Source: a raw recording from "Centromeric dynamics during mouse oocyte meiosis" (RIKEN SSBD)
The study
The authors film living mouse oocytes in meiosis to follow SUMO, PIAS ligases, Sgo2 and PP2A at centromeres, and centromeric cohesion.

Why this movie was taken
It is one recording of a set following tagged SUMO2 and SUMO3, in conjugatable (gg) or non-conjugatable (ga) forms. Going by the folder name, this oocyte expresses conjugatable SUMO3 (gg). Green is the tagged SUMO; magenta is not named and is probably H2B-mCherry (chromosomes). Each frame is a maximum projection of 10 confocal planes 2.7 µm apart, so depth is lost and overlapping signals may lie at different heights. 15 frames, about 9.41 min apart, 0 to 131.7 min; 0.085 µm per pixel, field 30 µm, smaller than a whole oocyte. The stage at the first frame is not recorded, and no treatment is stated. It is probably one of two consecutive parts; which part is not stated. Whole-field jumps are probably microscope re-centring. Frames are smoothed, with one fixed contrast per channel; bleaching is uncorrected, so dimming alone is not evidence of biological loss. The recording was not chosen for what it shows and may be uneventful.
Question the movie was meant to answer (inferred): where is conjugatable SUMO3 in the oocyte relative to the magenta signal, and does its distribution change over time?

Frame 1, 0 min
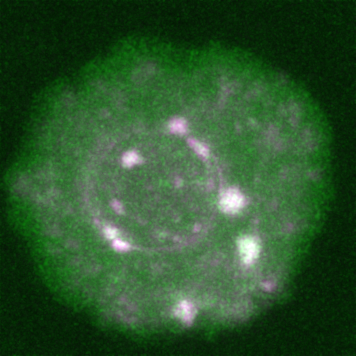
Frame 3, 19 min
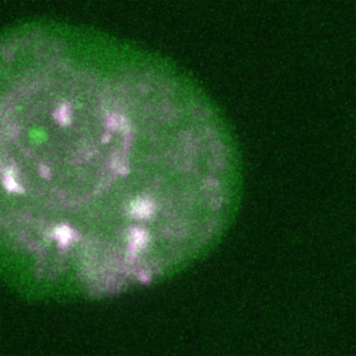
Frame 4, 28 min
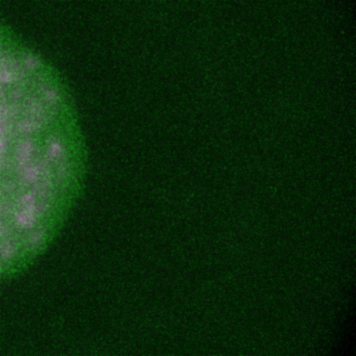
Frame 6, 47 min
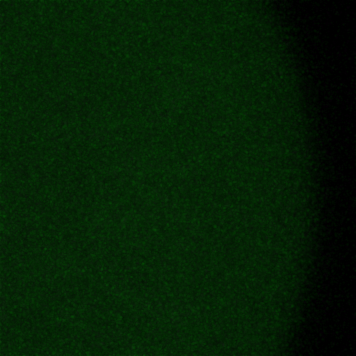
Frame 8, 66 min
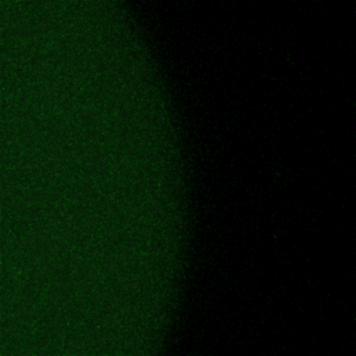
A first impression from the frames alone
SUMO3 bodies without chromatin appear over the nucleolus within minutes and differ in size between frames. Seen: at 0 min no bright SUMO3-only focus stands out inside the nucleolar rim. At 9 min there is one small sharp focus and a fainter, broader one. At 19 min a broader bright focus, about twice as wide as the small one, has a fainter neighbour, and none has matching chromatin signal. Inference: SUMO3-rich bodies could be forming, fusing or growing at the nucleolus shortly before meiosis resumes, or existing bodies could be moving through coarsely spaced planes. Established knowledge from the notes: endogenous SUMO forms nucleolar dots in mouse oocytes. A change over roughly 10 min would be faster than static dots imply, but identities between frames are not established.

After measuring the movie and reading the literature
SUMO3 spots without chromatin over the oocyte nucleolus
In all four live mouse oocytes examined, compact spots of tagged SUMO3 with no chromatin-marker signal appear over or at the rim of the nucleolus while the nucleus is intact; in two of them spots look brighter or wider ten minutes later, but the images cannot show whether a spot grew, two different spots were seen, or a spot moved between focal planes.

What cannot be tested comes first. These are maximum projections of planes 2.7 µm apart, taken every 9.4 min, with no single planes and no non-conjugatable control with an intact nucleus. Projection alone could make a spot appear or brighten, and whether spots form, fuse or grow stays open.

Before meiosis resumes, much of the oocyte's chromatin wraps one large nucleolus. Tagged SUMO3 marks the bright chromatin clumps and also makes spots over the nucleolus without chromatin-marker signal. These are real: at 9 min a sharp one stands 32 noise deviations above background and a fainter one 12; at 19 min a broader one stands at 23; at 0 min the strongest is 9. Widths are 0.61 and 1.22 µm, so 'twice as wide' is right. One detail is wrong: the clear faint neighbour at 19 min carries chromatin signal.

The oocyte is rolling out of the field. Chromatin clumps matched by eye vary up to 1.9-fold in green signal over these frames, like the spots, but only 1.2-fold in width. In a simulation a body between planes loses half to nearly all its signal while its width hardly changes. Depth can therefore explain appearance and brightness, but not a sharp, brighter spot becoming a broad, dimmer one. That leaves two bodies, or one that changed. The best rigid rotation of the landmarks carries the later body close to the earlier sharp one, but other solutions fit nearly as well and the bootstrap is only suggestive. It does not bring the fainter 9 min focus there, which weighs against fusion. A hidden body at 0 min was looked for and not shown.

In 3 of 3 other SUMO3 oocytes such spots are present from the first frame, so sudden formation is not the rule. In one (L17) a faint spot becomes at least 2.8 times brighter between frames 2 and 3, with condensing chromatin from frame 5; its apparent swelling is mostly display clipping and its position is not continuous. In L13 the spot changes slightly over three frames and is not detected in the fourth. In L12 spots cannot be tracked. Breakdown itself is not seen in the main movie.

Endogenous SUMO dots in the oocyte nucleolus are published from fixed cells (PMC9194678). The probable source paper could not be read. What is left is a live view of a known kind of body in four oocytes, with an undecided hint of change. Fine z steps every minute, with the non-conjugatable form filmed before breakdown, would decide it.

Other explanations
1. Real growth, fusion or recruitment: about 25%.
For: main-movie width change exceeds the landmark scatter; the two 9 min foci sum to 69 (lower limit) against 77 at 19 min, as fusion would give. L17, 1 of 3 sister oocytes: aperture 30, 47, at least 130, at least 112 at frames 1-4, with condensing chromatin from frame 5.
Against: the rise is within what missed planes can do in the simulation. L17 FWHM with saturation excluded is 0.77, 0.88, 0.72, 0.90 µm, so most apparent enlargement is clipping. L17 position is not continuous: miss 2.1, 0.7, 4.6 µm, landmark residuals to 2.3 µm. L13 changes only slightly (FWHM 1.16, 1.38, 1.43 µm; aperture 87, 93, 101), and no chromatin-free blob is detected at that place in its frame 4. In the three rotation solutions the broad 9 min focus maps no nearer than about 2.3 µm to the 19 min body, against fusion of these two.

2. Aggregates of overexpressed tagged SUMO3, compatible with either dynamic: about 40% as to what the bodies are. For: exogenous protein; number and brightness vary between oocytes, and L12 and L13 also have bright chromatin-free bodies away from the nucleolus. Against: endogenous SUMO2/3 makes nucleolar dots. No usable ga control.

3. Noise or hot pixels, under 2%: 23-32 SD, several pixels wide, seen in 4 of 4 oocytes.

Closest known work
PMC9194678 (Udagawa 2022, opened): endogenous SUMO forms dot-like signals in the nucleolus of maturing mouse oocytes, co-localised with PML clients (ATRX/DAXX), in 92.2% of 34; SUMO also marks peri-centromeric heterochromatin and, in SN oocytes, the perinucleolar rim. Same: SUMO dots at the nucleolus and chromocentre signal. Differs: fixed cells, endogenous protein, mostly younger growing oocytes, no time course. Left as new: live frames of tagged SUMO3 spots in 4 oocytes with an intact nucleus, and an undecided hint of change over about 10 min.
Ihara 2008 (UBC9 in oocyte nuclear speckles; reference only, a check, not opened): another SUMO-pathway body.
PMC8082495 (abstract only): FBL-GFP forms a few bright dots in the nucleolus of SN oocytes; another protein.
PMC11982682 (abstract only): SR-protein speckles aggregate in SN oocytes; another protein.

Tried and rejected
- Planar registration of the nucleus: rejected, landmarks do not move by one 2D transform (a check for L17; main movie seen).
- 3D rigid fit from three views: ambiguous, several solutions; bootstrap only suggestive.
- Gaussian fits with free background diverged or were unstable for several bodies, including the 19 min one; redone with ring background and saturated pixels excluded.
- Half-maximum diameters in L17 suggested widening from 0.77 to 1.32 µm; rejected as mainly clipping.
- The sampling simulation uses a separable PSF with assumed axial widths and no defocus cone: a plausibility test only.
- Non-conjugatable comparison: the only ga movie listed is SUMO2 and starts after breakdown.

